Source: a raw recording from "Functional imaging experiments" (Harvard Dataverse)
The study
The authors use two-photon imaging of mushroom body output neurons in head-fixed adult female Drosophila walking on an air-supported ball. The dataset covers 27 flies, one neuron type each (MBON03, MBON04 or MBON22), recorded in five 5-minute trials before, during and after a second, freely moving fly is let in. Flies were single- or group-housed.

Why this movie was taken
It is trial 4 of 5 for one fly, inferred from its label to be group-housed, 1 h after the second fly entered and with it still present. The control is this fly's first trial, alone. MBON03 (MBON-beta'2mp) neurites express both markers. Top, green: GCaMP6s (calcium). Middle: GCaMP6s dF/F, black (0 or less) to pale yellow (3 or more), relative to each pixel's 20th percentile, with dim pixels damped. Bottom, magenta: tdTomato, insensitive to calcium. Single plane, 0.311 µm/pixel, orientation unknown; 300 frames 1.00 s apart, each a mean of 8 raw frames, aligned and smoothed. Exposed edges are filled by reflection. There is no timed stimulus, and walking and encounters are not shown. Focal drift, deformation and bleaching are uncorrected, so changes shared with tdTomato may not be calcium. The authors excluded the first minute because laser onset appeared to affect fluorescence.

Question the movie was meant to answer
Does MBON03 calcium activity vary over these 5 minutes, and if so when and where?

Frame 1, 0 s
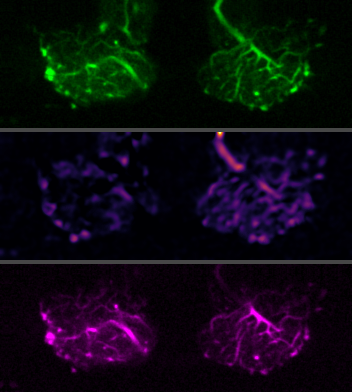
MBON03 reads out the mushroom body. In work elsewhere, its dendrites in the β'2 zone of each medial lobe collect Kenyon cell input, nearby dopaminergic axons adjust the strength of those synapses, and its glutamatergic output helps bias approach or avoidance. Calcium entering with synaptic drive and spikes brightens GCaMP6s over about a second, so at this frame rate single spikes merge into slower rises. The trial asks whether this activity varies an hour into another fly's company, but no behaviour is shown to pair it with.

Two branched neurite fields, probably one per hemisphere, lie either side of the midline. One is joined by a thick neurite that divides into finer branches and beaded tips; the other is cut through different branches. The GCaMP6s signal is already above each pixel's low reference: strongly along the thick neurite and moderately through its arbor, but weaker and patchier in the opposite one. The thick neurite's upper stretch is bright in GCaMP6s yet faint in tdTomato, which may mean raised calcium or just different marker distribution. Its extreme value at the field edge may come from edge filling. As this is laser onset, in the minute the authors excluded, I would not yet call it a neural response or a real difference between sides.

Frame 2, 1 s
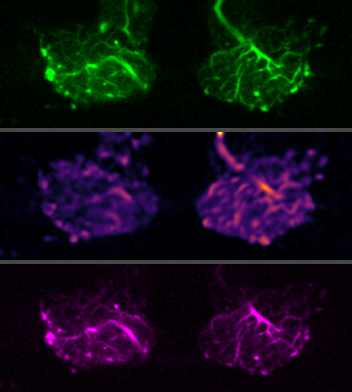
MBON03 calcium probably rises across both dendritic fields within this second. GCaMP6s brightens by 27 to 29% through the main branches, fine twigs and beaded tips together, and the field that was patchy is now nearly filled in, though its partner remains stronger. tdTomato brightens by only 3% in the same branches, so a focus shift or a change in the excitation of both markers is an unlikely cause.

A rise this broad and bilateral suggests input shared by the two sides, such as Kenyon cell drive onto many dendritic branches or a change in brain state, rather than a local event on one twig. The upper stretch of the thick neurite does not join in and stays level, so its high signal at the start was not simply an early part of this rise. A similar rise follows scan onset in this fly's other four trials, including the one recorded alone. A response to the laser's light or heat is therefore the likeliest trigger, and the other fly is not needed to explain it.

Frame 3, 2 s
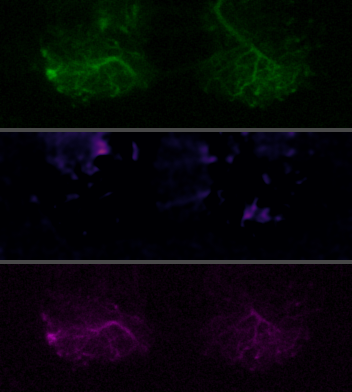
The brain has probably moved relative to the imaging plane, which dims the neurites without showing any fall in MBON03 calcium. GCaMP6s and tdTomato dim together in both dendritic fields, and the branches themselves change. The thick oblique branch fades on the side with the stout neurite while a descending one stands out, and the beaded tips at the edges of both fields largely disappear. Calcium cannot dim tdTomato or swap one branch for another, and the faint glow of the tissue at the midline brightens meanwhile, so the laser has not simply weakened. The cause is probably a body movement or pull on the brain, though no behaviour is shown to confirm it.

The few spots of raised dF/F fit neurites newly entering focus, as does a faint, thin process now seen reaching across the midline between the fields. GCaMP6s relative to tdTomato is no lower than a second ago in either arbor, so the calcium rise at 1 s probably persists beneath the shift.

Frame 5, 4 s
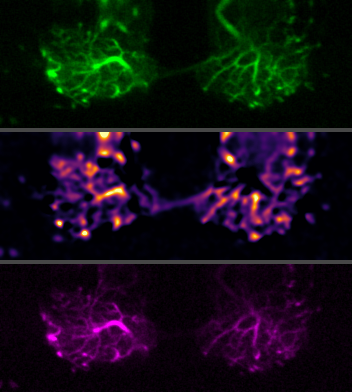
The brain apparently keeps moving and then settles into a sharper plane, so this surge is mostly neurites coming into focus rather than MBON03 firing. At 3 s, branches in both fields are stretched and streaked in both markers, as expected if tissue moved while the image was being built. By 4 s, tdTomato brightens along with GCaMP6s in the same branches, looped twigs and beaded tips, most clearly in the thick branch opposite the stout neurite. The stout neurite now loses its oblique continuation into the arbor, and dF/F stays near zero there while neighbouring branches soar, which fits a different slice better than a calcium wave.

GCaMP6s relative to tdTomato stays raised in both arbors but eases by 4 to 7% from 3 to 4 s, so calcium may already be starting down from its onset peak. The process crossing the midline, probably an MBON03 neurite, is much clearer in GCaMP6s. In work elsewhere, each MBON-β'2mp puts its dendrites in the mushroom body opposite its cell body (PMC4273437), so its neurite has to cross. tdTomato here is too faint to separate activity from focus. This is still in the excluded first minute.

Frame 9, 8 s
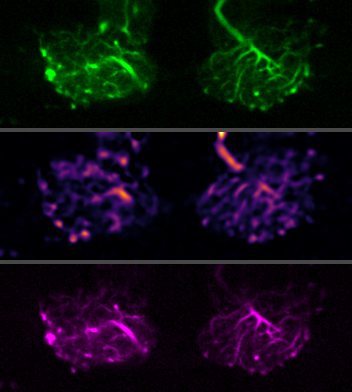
MBON03 calcium probably subsides from its onset peak while the brain holds its displaced position until 6 s and then slides back within about two seconds. GCaMP6s relative to tdTomato falls steadily from 4 to 8 s, by about 15% in the stout neurite's arbor and 7% opposite. The changes in individual branches are mostly positional. The stout neurite regains its oblique continuation and side branches by 7 s, while the looped twigs beside it disappear. In the opposite arbor the thick branch now runs down toward the midline, and tdTomato makes the same switches. The process crossing the midline fades at 7 s and is gone at 8 s, probably having left the plane.

The three steady seconds suggest a held shift, perhaps postural, rather than continuous jitter. The slice now closely resembles the opening one, yet dF/F is only modest across both arbors, so calcium is probably lower than at 1 s. A waning response to laser onset would fit. The stout neurite's upper stretch stays high in GCaMP6s with weak tdTomato, so its activity remains unresolved.

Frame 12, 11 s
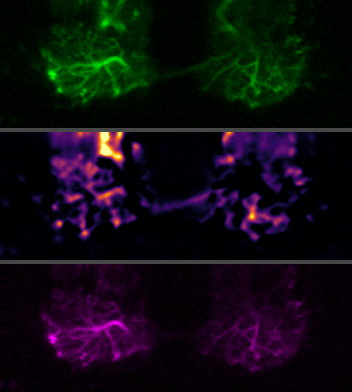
MBON03 calcium shows no clear change while the brain holds still to 9 s: GCaMP6s and tdTomato keep the same branches and nearly the same levels in both arbors. The brain then starts to shift at 10 s and moves further by 11 s, probably from another body movement or pull. Both markers lose the oblique continuation of the stout neurite and show a descending branch instead. In the opposite arbor, the thick branch becomes an arch with a fan of finer dendrites.

The process crossing the midline returns in step with this shift, as it did at 2 to 4 s, which strengthens the case that focus rather than firing governs its appearance. The stout neurite's upper stretch also weakens as the slice changes, so its persistent high dF/F was at least partly positional. The neurites above the opposite arbor now give extreme dF/F with little tdTomato; added calcium is possible, but a new slice and edge filling could explain it.

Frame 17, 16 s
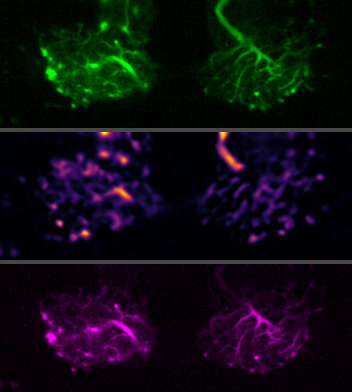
MBON03 calcium probably falls modestly in the stout neurite's arbor from 14 to 16 s, once the brain has largely settled. GCaMP6s relative to tdTomato drops by about 8% there but hardly changes in the opposite arbor, although dF/F fades along the thick branch and many fine dendrites on that side too. Waning input to one hemisphere combined with the slow decay of GCaMP6s would fit. The brain is still sliding slightly over these seconds, and the crossing process is fading out, so part of the dimming opposite is probably positional.

The surge before it is refocusing rather than activity. The arbors stay displaced and dim slightly in both markers at 12 s, then slide back at 13 to 14 s. tdTomato sharpens along with GCaMP6s as the stout neurite regains its oblique continuation, and GCaMP6s relative to tdTomato does not rise in the stout neurite's arbor and climbs by only about 5% opposite. All of this is still in the excluded first minute.

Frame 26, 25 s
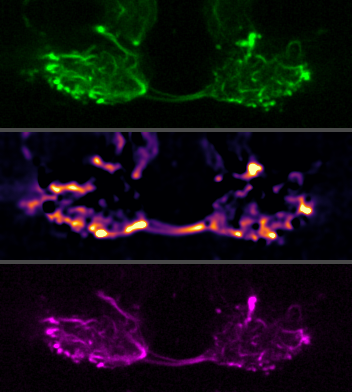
The brain makes its largest shift so far, so the extreme dF/F at 25 s probably reports newly sampled MBON03 neurites more than a calcium burst. Before it, the slice wavers slightly at 17 and 19 to 21 s and returns by 22 to 23 s. GCaMP6s relative to tdTomato sinks by about 9% in the stout neurite's arbor and 7% opposite by 20 s, then recovers on the stout side by 24 s, which may be a small dip in calcium. The brain moves by 24 s, then jumps within the next second. Both markers lose the stout neurite and gain a short thick stub, beaded dendrite tips along the rims and a midline crossing.

This crossing is not the process seen at 4 and 11 s: it sags about 8 µm away in the plane, is strong in tdTomato as well as GCaMP6s, and has at least two strands, perhaps one from each hemisphere. The brain has therefore probably moved in another direction, exposing a second midline path of MBON03 neurites. High dF/F is expected when a pixel usually dark suddenly holds a neurite. GCaMP6s relative to tdTomato is only about 10% higher than a second before, and that on the stout neurite's side, so any added calcium is modest.

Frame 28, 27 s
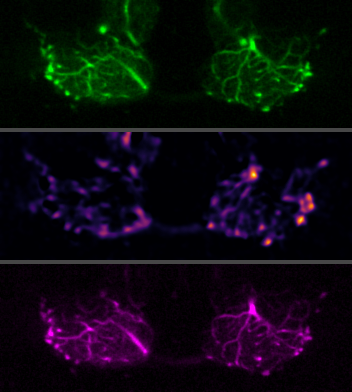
The brain holds its displaced position for about a second and then moves most of the way back by 27 s, so the collapse of the extreme dF/F does not show MBON03 falling silent. At 26 s the same branches remain and dF/F eases slightly in both arbors. The midline crossing dims in both markers too, so slight drift could explain this, though a small calcium decline is possible.

By 27 s both markers lose most of the crossing, and the short stub gives way to a junction from which several dendrites fan out. The stub was therefore probably another cut through the stout neurite's base. The straight thick branch in the opposite arbor is bright in GCaMP6s and tdTomato yet has dF/F near zero, so its calcium is probably close to its low reference here. The remaining raised spots, mainly at outer tips beyond the fan, also contain tdTomato, and their elevation may be positional.

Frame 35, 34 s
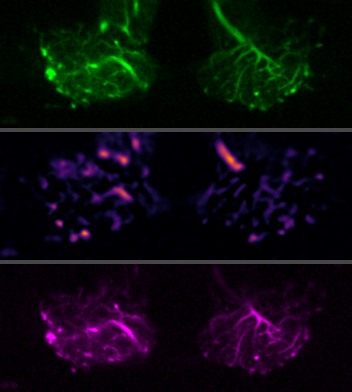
MBON03 calcium probably falls in both arbors between 28 and 33 s, then begins to recover within a second. By 28 s the brain has finished sliding back: both markers regain the stout neurite's oblique continuation, and the midline crossing is gone. A slight stray at 30 s soon reverses. The slices at 28 and 33 s are closely matched in tdTomato, yet GCaMP6s relative to tdTomato falls steadily by about 22% in the stout neurite's arbor and 10% opposite, and dF/F drops to near zero in most fine dendrites. Weaker shared input could explain this, with more lost on one side.

At 34 s the rise is partly positional. In both markers the stout neurite's junction narrows into a fan of finer dendrites, the rim tips change, and the thick branch opposite becomes more arched. No crossing appears, so the brain probably moved differently from the 25 s jump. GCaMP6s nevertheless climbs by about 15% in both arbors while tdTomato stays within 3%, so some real calcium increase is likely.

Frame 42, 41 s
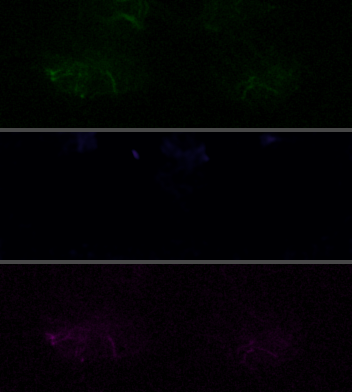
The brain probably moves far enough by 41 s to carry most of both MBON03 arbors out of the imaging plane, so the near-total loss of dF/F does not show the neurons falling silent. tdTomato collapses along with GCaMP6s, which falling calcium cannot cause. Weaker laser power would dim the same branches and everything else in view. Instead the faint remnants are different branches, a short arc and rim tips in one arbor and a small low fork in place of the stout neurite and its fan in the other, while the faint glow of the midline tissue brightens slightly, as it did at 2 to 3 s.

Before this, MBON03 calcium shows no clear change from 34 to 36 s. From 36 to 40 s GCaMP6s relative to tdTomato climbs by about 8% in the arbor opposite the stout neurite, where dF/F spreads more evenly by 39 s, but not in its partner, so a small one-sided rise is possible. dF/F eases in the stout neurite's upper stretch as its tdTomato also weakens. At 40 s both arbors dim and blur and faint crossing strands reappear, suggesting that the displacement was already beginning.

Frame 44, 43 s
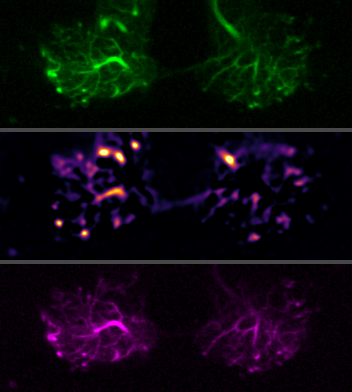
The brain probably moves back in two steps, so the return of signal does not show MBON03 resuming activity. At 42 s GCaMP6s and tdTomato recover together in both arbors, and the branches resemble the faint ones at 41 s: the short arc is now a strong descending branch, the same rim tips shine, and the low fork is the centre of a star of dendrites. The tissue is therefore probably still displaced, and now stays in one place for more of the averaged second.

By 43 s the slice changes again in both markers. The stout neurite and its fan return, and the opposite arbor shows a thick arch and beaded tips. dF/F stays patchy, strongest in the arch, some tips and the stout neurite's lower end, as expected from newly sampled neurites. GCaMP6s relative to tdTomato is no higher in either arbor than at 40 s, which argues against a shared calcium rise. The midline crossing remains faint.

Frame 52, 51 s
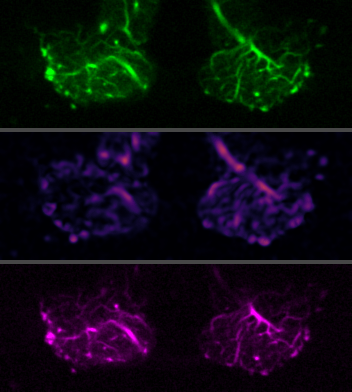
MBON03 calcium may rise modestly around 50 to 51 s, most clearly in the arbor of the stout neurite, as the brain finishes returning from its displacement. The slice holds to 44 s, then moves back by 46 to 47 s: GCaMP6s and tdTomato both regain the stout neurite's oblique continuation, the arch opposite becomes a longer slanting branch, and the midline crossing fades. The extreme, patchy dF/F shrinks with this move, so most of it was positional.

From 48 to 50 s, low dF/F spreads through nearly all the fine dendrites on the stout neurite's side, while tdTomato keeps much the same branches. By 51 s a weaker, similarly even signal covers the opposite arbor. Such evenness suits modest input shared by many dendrites better than a few neurites newly entering focus. However, the oblique continuation is still sharpening in both markers, and the stout neurite's upper stretch loses dF/F meanwhile, so continued drift could explain part of it.

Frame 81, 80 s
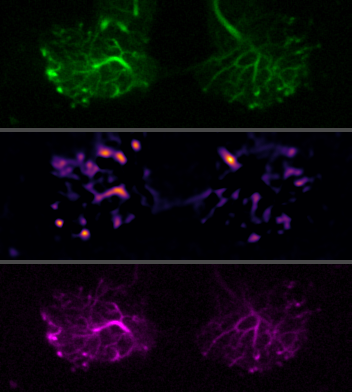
MBON03 calcium rises sharply in both arbors at 68 s, just after the excluded first minute, and then drains away over about 11 s. From 66 to 68 s, GCaMP6s brightens by 21 to 26% while tdTomato brightens by only 4 to 5%, and dF/F fills the fine dendrites and the spaces between them on both sides. Input shared by the two hemispheres, such as Kenyon cell drive, would fit. By 79 s GCaMP6s relative to tdTomato has fallen by about a quarter opposite the stout neurite and a third on its side. A smaller earlier rise, strongest in the stout neurite's arbor, lasts until about 55 s and is gone by 57 s. A weaker one appears around 61 s.

At 75 s dF/F seems to survive only in the stout neurite's arbor, but GCaMP6s relative to tdTomato is falling on both sides, so this is one shared decline rather than a one-sided loss. The stout neurite's upper stretch dims in tdTomato too, which points to a small shift there.

By 80 s the brain has moved much further. Both markers lose the stout neurite's oblique continuation for a dendrite fan, the branch opposite becomes an arch, and the midline crossing returns in GCaMP6s. The intense dF/F patches are therefore positional, and beneath them calcium is still low.

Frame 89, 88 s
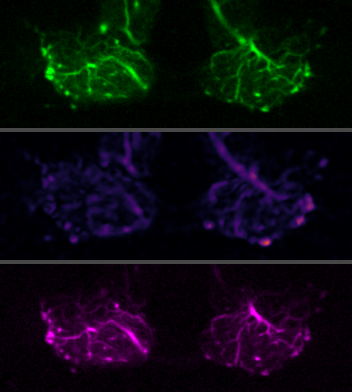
MBON03 calcium rises in both arbors between 82 and 83 s, and brain movement does not account for it. The brain slides partway back at 81 s, is displaced again at 83 to 84 s, then returns by 85 s and shifts a little more by 88 s. The midline crossing nearly vanishes, reappears and vanishes again with these shifts, so its changes remain positional.

Matched slices time the rise. The displaced views at 80 and 83 s show the same branches in tdTomato, yet GCaMP6s relative to it is 10 to 16% higher at 83 s. The returned views at 81 and 85 s also match, and again GCaMP6s has gained, by about 12% opposite the stout neurite and more than 20% in its arbor, where dF/F in fine dendrites goes from nearly absent to clear. Increased shared input could produce this. By 88 s the patches give way to an even, slightly stronger elevation through both arbors. The stout neurite's upper stretch and the brightest rim tips, also strong in tdTomato, may still reflect focus.

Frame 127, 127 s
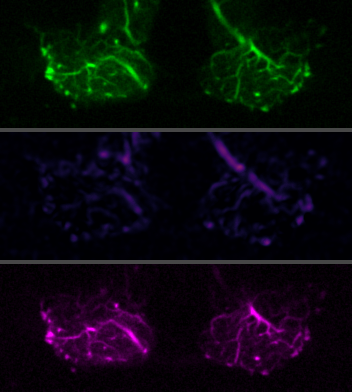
MBON03 calcium peaks in both arbors at 94 to 95 s, a rise about as large as the one at 68 s, and is at its lowest near 116 s. From 92 to 95 s GCaMP6s brightens by about 20% opposite the stout neurite and nearly 40% in its arbor, against 4 to 7% in tdTomato. dF/F fills even the fine dendrites and the spaces between resolved branches, so focus or bleaching cannot easily explain it. Broad shared input, such as Kenyon cell drive, would fit. The opposite arbor falls back by 97 s, whereas the stout neurite's side stays raised until about 101 s, suggesting unequal drive or excitability.

The brain shifts at 108 to 110 s, dimming both markers and bringing a faint crossing into view, is back by 112 s, and is displaced again only briefly at 114 s, so the intense patches then are positional. In the settled slice at 116 s, GCaMP6s relative to tdTomato is roughly a quarter to a third below its peak. A smaller bilateral rise follows, building from 120 s to 126 s and largely gone at 127 s, when modest dF/F persists along the stout neurite.

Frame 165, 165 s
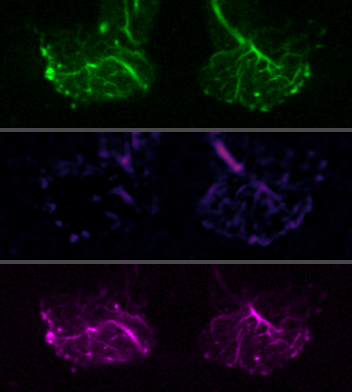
MBON03 calcium rises in both arbors from 134 s, peaks at 139 s and is back down by 142 to 143 s, an episode close in size to the one at 95 s. It starts from a low at 129 to 130 s and coincides with a brief displacement at 134 s. At 135 to 137 s it is stronger in the stout neurite's arbor, and by 139 s both sides are engaged. dF/F spreads through fine dendrites and the spaces between them, and tdTomato brightens only 3 to 7% against about 40% in GCaMP6s, so focus is an unlikely cause. Broad input reaching the two hemispheres a few seconds apart would fit.

The brain is displaced only afterwards, at 146 s: both markers dim and blur, and the midline crossing returns. Much the same slice is back at 152 and 159 s, with little dF/F beyond the junction, rim tips and a few branches, which are probably positional. A weak, brief rise at 155 to 156 s fills both arbors in between.

After another displacement at 162 s, low, even dF/F fills only the stout neurite's arbor at 165 s. GCaMP6s relative to tdTomato is also slightly higher on that side, so a small one-sided rise is plausible. The bright upper stretch of the stout neurite is better explained by a small shift.

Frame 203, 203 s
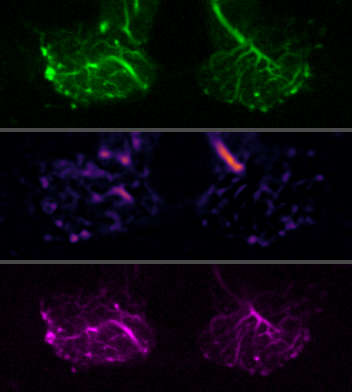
MBON03 calcium rises in both arbors at 167 to 168 s and again at 179 s, stays raised opposite the stout neurite until about 190 s, and then falls to a low by 198 s. The first rise accompanies a small displacement at 166 s, but at 168 s the slice is settled: GCaMP6s is about 30% above its 161 s level opposite the stout neurite and 50% above it on its side, against 8% in tdTomato. It has mostly gone by 171 s. At 177 to 178 s the brain is displaced, with both markers softer and the midline crossing back, and by 179 to 180 s, as the slice returns, dF/F fills fine dendrites on both sides. Shared input would fit these bilateral peaks.

From 184 to 190 s the opposite arbor leads, the reverse of 95 s, so neither side consistently dominates. By 198 s GCaMP6s relative to tdTomato has dropped by about 30% in the stout neurite's arbor, where dF/F nearly vanishes, and by about 20% in the opposite one, which keeps a modest patchy signal. tdTomato changes little, so waning input would fit.

Brief displacements come at 196 and 199 to 200 s. By 203 s dF/F returns in patches and calcium recovers modestly. The strong signal in the stout neurite's upper stretch is probably a small shift.

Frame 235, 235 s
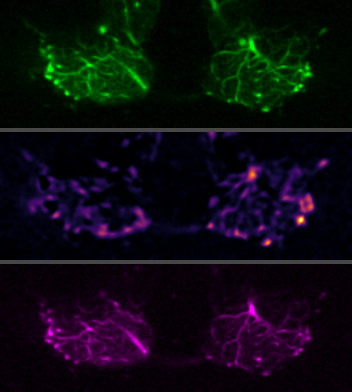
MBON03 calcium goes through three bilateral rises here, a small one near 205 s, a strong one peaking at 216 s, and another that begins at about 234 s. The first is over by 209 s. The second begins as the brain is displaced at 213 to 214 s, but GCaMP6s relative to tdTomato keeps climbing to 216 s and stays raised in the settled slice at 217 to 220 s, when even dF/F fills both arbors. It then ebbs by about a quarter to a low at 228 to 229 s. From 233 to 235 s it rises again by about 17% on both sides.

Matched slices support this. At 208, 224 and 235 s, tdTomato shows nearly the same view, with a bright stout-neurite junction, a descending branch and a faint midline crossing. The same rim tips and junction are raised each time, so those patches are mainly positional, but only at 235 s does dF/F also spread through fine dendrites. Shared input to both hemispheres would fit.

The stout neurite's upper stretch does something else: it peaks at 214 s, when tdTomato in the arbors dims and the crossing appears along a different path. It seems to follow displacement, not the arbors' calcium.

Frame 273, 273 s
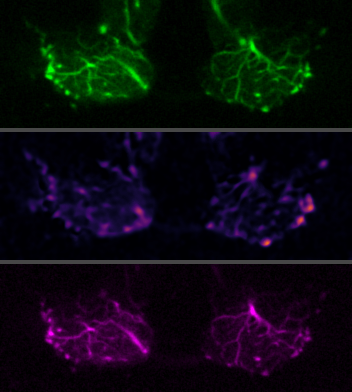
MBON03 calcium stays raised until 237 s, falls to a low by 245 to 247 s, and then returns in a series of short rises that become uneven between the two arbors. The slice shifts by 241 s: both markers show the stout neurite running into its oblique continuation, so the dF/F in its upper stretch is positional, while the low, even signal in both arbors fits calcium still subsiding. A brief bilateral rise at 249 to 250 s is over by 254 s, when the slice again matches 235 s and most fine dendrites are dim. This supports raised calcium at 235 s.

By 260 s an even signal fills the stout neurite's arbor and the spaces between its branches. From 264 to 267 s both arbors are raised together. Then they part: GCaMP6s relative to tdTomato drops by about 18% in the stout neurite's arbor by 271 s, while the opposite one holds and is at its highest by 273 s. The slice at 271 s is still close to the earlier one, so partly independent input to each side is a reasonable explanation. However, the brain is briefly displaced at 272 s and the midline crossing weakens by 273 s, so tilt could contribute to the last change.

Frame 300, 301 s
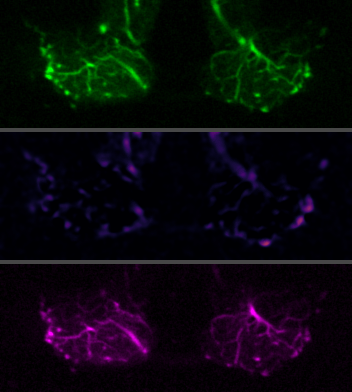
MBON03 calcium rises first in both arbors at about 274 s and then more strongly on one side, the clearest sign yet that the two hemispheres' arbors can diverge. At 274 to 278 s dF/F fills both. From 279 to 283 s the stout neurite's arbor climbs further, to about 35% above its 271 s level in GCaMP6s relative to tdTomato, while the opposite arbor holds and then eases slightly. tdTomato changes by 5% or less on both sides, so a tilt is an unlikely main cause. Unequal Kenyon cell or other local input could explain this. The rise is still visible at 288 s and is gone from the stout neurite's arbor by 292 s and from its partner by about 294 s.

The midline crossing is faintly raised at 283 and 292 s, so small shifts continue. By 301 s the stout neurite's upper stretch regains dF/F as its oblique continuation strengthens slightly in tdTomato, probably positional.

Overall, MBON03 calcium varies in about a dozen rises after the first minute, each lasting a few to some 15 s, usually shared by both arbors and sometimes uneven between them. The largest come near 68, 95, 139, 168, 179, 216, 235 and 280 s. One trial without behaviour cannot link them to the other fly.

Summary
MBON03 dendrites collect Kenyon cell input in the β'2 zone of each medial lobe. In work elsewhere, dopamine adjusts those synapses, and MBON03's glutamatergic output biases approach or avoidance. GCaMP6s follows the resulting calcium over about a second.

Two processes shaped this recording. The brain repeatedly moved relative to the plane, swapping branches in both markers (2–7, 11, 25, 80, 83–84, 108–110, 114, 146, 162, 177–178, 196 and 213 s, among others). It brought two different midline crossings in and out of view, about 8 µm apart. Much of the most intense, patchy dF/F, as at 11 and 25 s, was therefore positional, and the near-blank 41 s frame does not show silence.

Beneath the shifts, calcium rose and fell in both arbors about a dozen times after the first minute, each rise lasting a few to some 15 s. The largest peaked near 68, 95, 139, 168, 179, 216, 235 and 280 s, with clear lows near 82, 116, 129, 198 and 229 s. Fluctuating Kenyon cell or other shared input could explain this, but that input was not imaged.

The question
Yes, probably: MBON03 calcium varies. GCaMP6s relative to tdTomato changes by up to about a third between peaks and lows at nearly matched slices, as from 68 to 79 s and 95 to 116 s, while tdTomato changes by 10% or less. After the first minute, position explains less than a tenth of this variation, and the two arbors follow each other closely (correlation 0.77).

The changes lie throughout the dendrites of both arbors, sometimes more on one side, most clearly near 280 s. The stout neurite's upper stretch does not share them: its dF/F follows its tdTomato and mostly reports position. The rise in the first seconds probably reflects laser onset, since it recurs in all five trials of this fly.

Nothing ties the rises to the other fly. The same fly alone, in trial 1, also fluctuates, with a spread of 4–6% against 7–10% here. The spread was 5–8% before the meeting, 7–8% just after it began and 10–12% at 2 h, so it grows with trial order. One fly, without behaviour, cannot separate company from time, bleaching or movement.

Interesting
1. The rises come at irregular intervals of roughly 10–35 s, with no repeating period in their autocorrelation, and engage two separate neurons together. A brain-wide state change is one candidate; walking is known to shift activity across the fly brain (PMC10168698). Confidence is high that the sides covary, low for the cause. Aligning ball rotation to the GCaMP6s/tdTomato ratio would test it.

2. The arbors can differ: the stout neurite's side was stronger at 97–99, 136 and 279–284 s, the opposite side at 184, 194–199 and 271 s. Local Kenyon cell or dopaminergic input could act on each hemisphere separately. Confidence is moderate near 280 s and low otherwise, since tilt or unequal sampling could contribute. Two-sided volumetric imaging, with odour delivered to one antenna, would test it.

3. The brain repeatedly enters displaced positions, sometimes for seconds, and returns to a similar slice. This may reflect posture, proboscis or gut movements. Movement is nearly certain; its cause is a guess. Several rises, as at 83, 134, 166–168, 177–179 and 213–216 s, begin around a displacement, so some may accompany body movement. Video of the proboscis, abdomen and legs, aligned to tdTomato motion, would test this.

